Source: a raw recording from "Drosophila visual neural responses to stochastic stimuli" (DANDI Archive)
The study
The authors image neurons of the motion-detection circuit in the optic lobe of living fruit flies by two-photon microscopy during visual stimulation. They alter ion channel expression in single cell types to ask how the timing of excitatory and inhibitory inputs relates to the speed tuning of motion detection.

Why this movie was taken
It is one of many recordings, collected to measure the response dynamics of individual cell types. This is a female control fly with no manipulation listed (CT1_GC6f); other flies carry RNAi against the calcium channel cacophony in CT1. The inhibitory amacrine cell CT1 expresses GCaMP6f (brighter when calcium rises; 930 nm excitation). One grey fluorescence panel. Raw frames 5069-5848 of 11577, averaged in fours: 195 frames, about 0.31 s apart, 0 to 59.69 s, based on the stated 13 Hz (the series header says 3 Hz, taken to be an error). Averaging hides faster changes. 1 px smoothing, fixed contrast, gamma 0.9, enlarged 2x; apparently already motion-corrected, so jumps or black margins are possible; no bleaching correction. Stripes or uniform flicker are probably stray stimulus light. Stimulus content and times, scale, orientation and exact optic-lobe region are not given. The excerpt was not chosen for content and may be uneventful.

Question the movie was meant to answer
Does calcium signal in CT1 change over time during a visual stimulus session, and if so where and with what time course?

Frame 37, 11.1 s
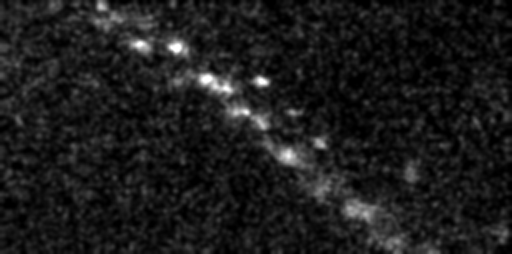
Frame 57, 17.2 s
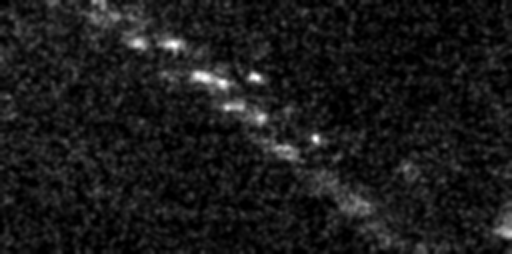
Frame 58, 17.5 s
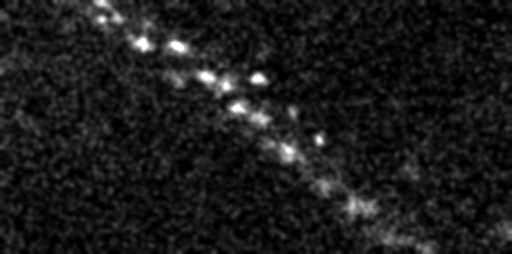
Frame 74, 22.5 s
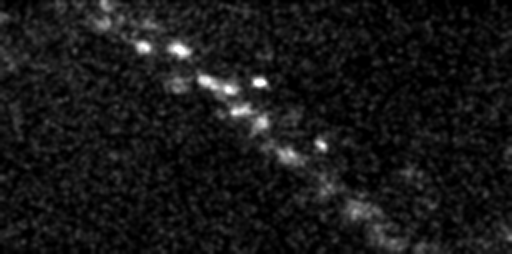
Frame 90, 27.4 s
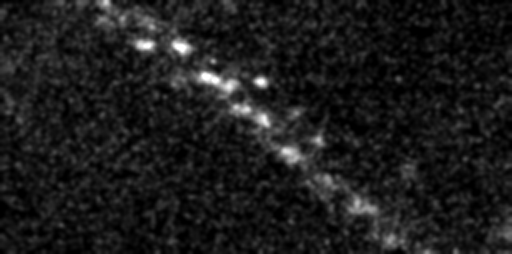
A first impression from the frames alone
CT1's largest shared swings, up and down, cluster in or at the edge of the quiet halves. Seen: all six layer-wide peaks listed in the summary (about 9.5, 11.1, 16.9-17.8, 27.1-27.4, 41.2-41.5, 59.7 s) and all five deep troughs (31.4, 39.7, 47.1, 50.6, 59.1 s) fall in a flicker-off half or at its edge, although mean signal is equal in both halves. So a lack of mean response may hide a change in variance or synchrony. Inference: if flicker marks local, stochastic stimulation, columns would be driven independently and average out, while during quiet they could share a common fluctuation (network state, behaviour or adaptation). Counter-evidence: the chain is also clearly dim at 4.9 s during flicker, smaller peaks occur in flicker (43.7, 56.6 s), and the events were picked after the fact. Stray light could also mask small swings, and the fly may simply move more in quiet.

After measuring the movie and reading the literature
Larger shared calcium swings between flicker bouts, unrepeated
In one fly's one-minute clip, the terminals of a single inhibitory visual neuron brightened and dimmed together more strongly in all five pauses between flicker bouts than in any of the six bouts, but only one of five other flies showed the same and about six large swings carry most of it.

CT1 is a single inhibitory amacrine cell whose terminals in each visual column are thought to work largely independently. In this control fly the chain of terminals rises and falls together. The question was whether these shared swings prefer the pauses between flicker bouts.

What speaks against it comes first. The pattern does not generalise: 1 of 5 other flies repeats it, a second control in which an injected effect is detectable does not, and three others with weak power lean the opposite way. Combined, the five others give p=0.62 and all six p=0.18. In this fly about six large swings carry it: removing three leaves p=0.009, removing four p=0.084, removing six p=0.20, and the typical spread hardly differs (MAD p=0.17). The reader's count of events is no better than shifted cycles (6 of 6 or 8 of 11; p=0.18-0.29), and some events fall at flicker onset.

Within this clip, the difference is nevertheless there. Stray light gives a 10.15 s cycle, half on. The layer mean varies more in 5 of 5 pauses than in any of 6 bouts (p=0.002), with equal mean. Terminals correlate at 0.34 in pauses and 0.18 in bouts; the shared swing is 16 versus 10 %. The swings are not locked to a phase of the cycle.

The swings probably are calcium. In troughs the chain falls to 0.63 of its neighbouring frames, while two tracked bright spots beside it stay at 0.95 and 0.98. They are unrelated to lateral shifts. Depth was not measured, and one spot slowly drifts about 7 px relative to the chain, so some deformation or axial drift exists.

Processing matters in two ways. A 60 s excerpt gives only eleven segments, so a chance grouping can look regular. Averaging four frames hides fast responses, and could hide variance that flicker adds. Neither averaging nor stray light explains the slow, large dips.

The reader's mechanism, columns driven independently by flicker, is not supported. Private variance is equal (p=0.77), although an added independent 10 % would have been seen. What falls is the shared part. Damping of ongoing activity by a dynamic scene would fit, and contrast normalisation is known for evoked medulla responses (PMC10256145), but this cause is untested.

The source paper was unreadable. I found no report of this in CT1 within ten searches. Chance grouping is the likeliest account; full recordings with stimulus and behaviour logs would decide.

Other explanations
1. Ongoing shared fluctuation damped by dynamic stimulation in some flies (contrast normalisation, or state): about 30 %. For: shared variance falls, private variance does not; not phase-locked (leave-one-cycle-out r=-0.19). Against: absent in one adequately powered control, five other flies combined p=0.62. Mechanism untested.
2. Unrecorded stimulus content or behaviour in the pauses: about 10 %. Image motion is not higher in pauses; no behaviour or stimulus log, so untestable here.
3. The reader's mechanism, columns driven independently by local flicker: about 5 %. It predicts more private variance in flicker: 0.0311 quiet, 0.0318 flicker, p=0.77, while an added independent 10 % SD is detected (p=0.002); 6 % is not (p=0.18). Fast responses are hidden by averaging four frames.
4. Axial motion or non-rigid shift: about 5 %. For: one spot drifts about 7 px relative to the chain and its displacement has r=0.22 with excursion size. Against: tracked spots keep their brightness.
5. Stray light: under 1 %. It adds noise in flicker, opposite to the effect.

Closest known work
Nearest opened: PMC10256145 (passages opened): dynamic surrounds reduce evoked medulla responses (Mi1, Tm1, Tm2, Tm3). Same: smaller signals in a dynamic scene. Differs: evoked local responses in other cells. Left as new, if it held: damping of ongoing swings shared across CT1 terminals.
PMC8371135 (passages opened): CT1 lobula terminals with GCaMP6f have local OFF fields and ON surround responses. Same cell; evoked receptive fields, no ongoing synchrony in the passages read.
PMC3012687 (passages opened): choice-linked modulation of optic lobe output under unchanged visual input. Differs: electrodes, flying flies.
PMC5971207 (abstract only): stimulus onset quenches correlated variability in cortex. Same kind of effect; other animal and circuit.

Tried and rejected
Could not be run: more cycles (only 60 s of roughly 890 s is decoded), raw 13 Hz frames, alignment with stimulus or behaviour, depth.
Went against the effect: MAD p=0.17, trimming p=0.07 (22); frame-to-frame p=0.074 (13); event-count shifts p=0.18-0.29 (13); dropping 4 or 6 events p=0.084, 0.20; each half alone p=0.10; combined flies p=0.18 (30).
Kept the effect: detrending p=0.011, dropping the first 1.2 s p=0.039 (22); removing the cycle average, ratio 2.5 (17); dropping 1, 2 or 3 events p=0.002, 0.004, 0.009 (30).
Rejected: lateral motion, saturation, duplicate frames, global brightness change. Following of stray light: flicker correlations -0.07 to 0.20 at lags 0-4 (13), not convincing. Correlation falls mildly with distance (0.57-0.40 quiet, 0.32-0.13 flicker; 22). All ten searches used; an eleventh was refused (29). My first draft said the off-chain spots were unchanged from fixed ROIs; one had read 0.81, so they were re-measured with tracking (30).

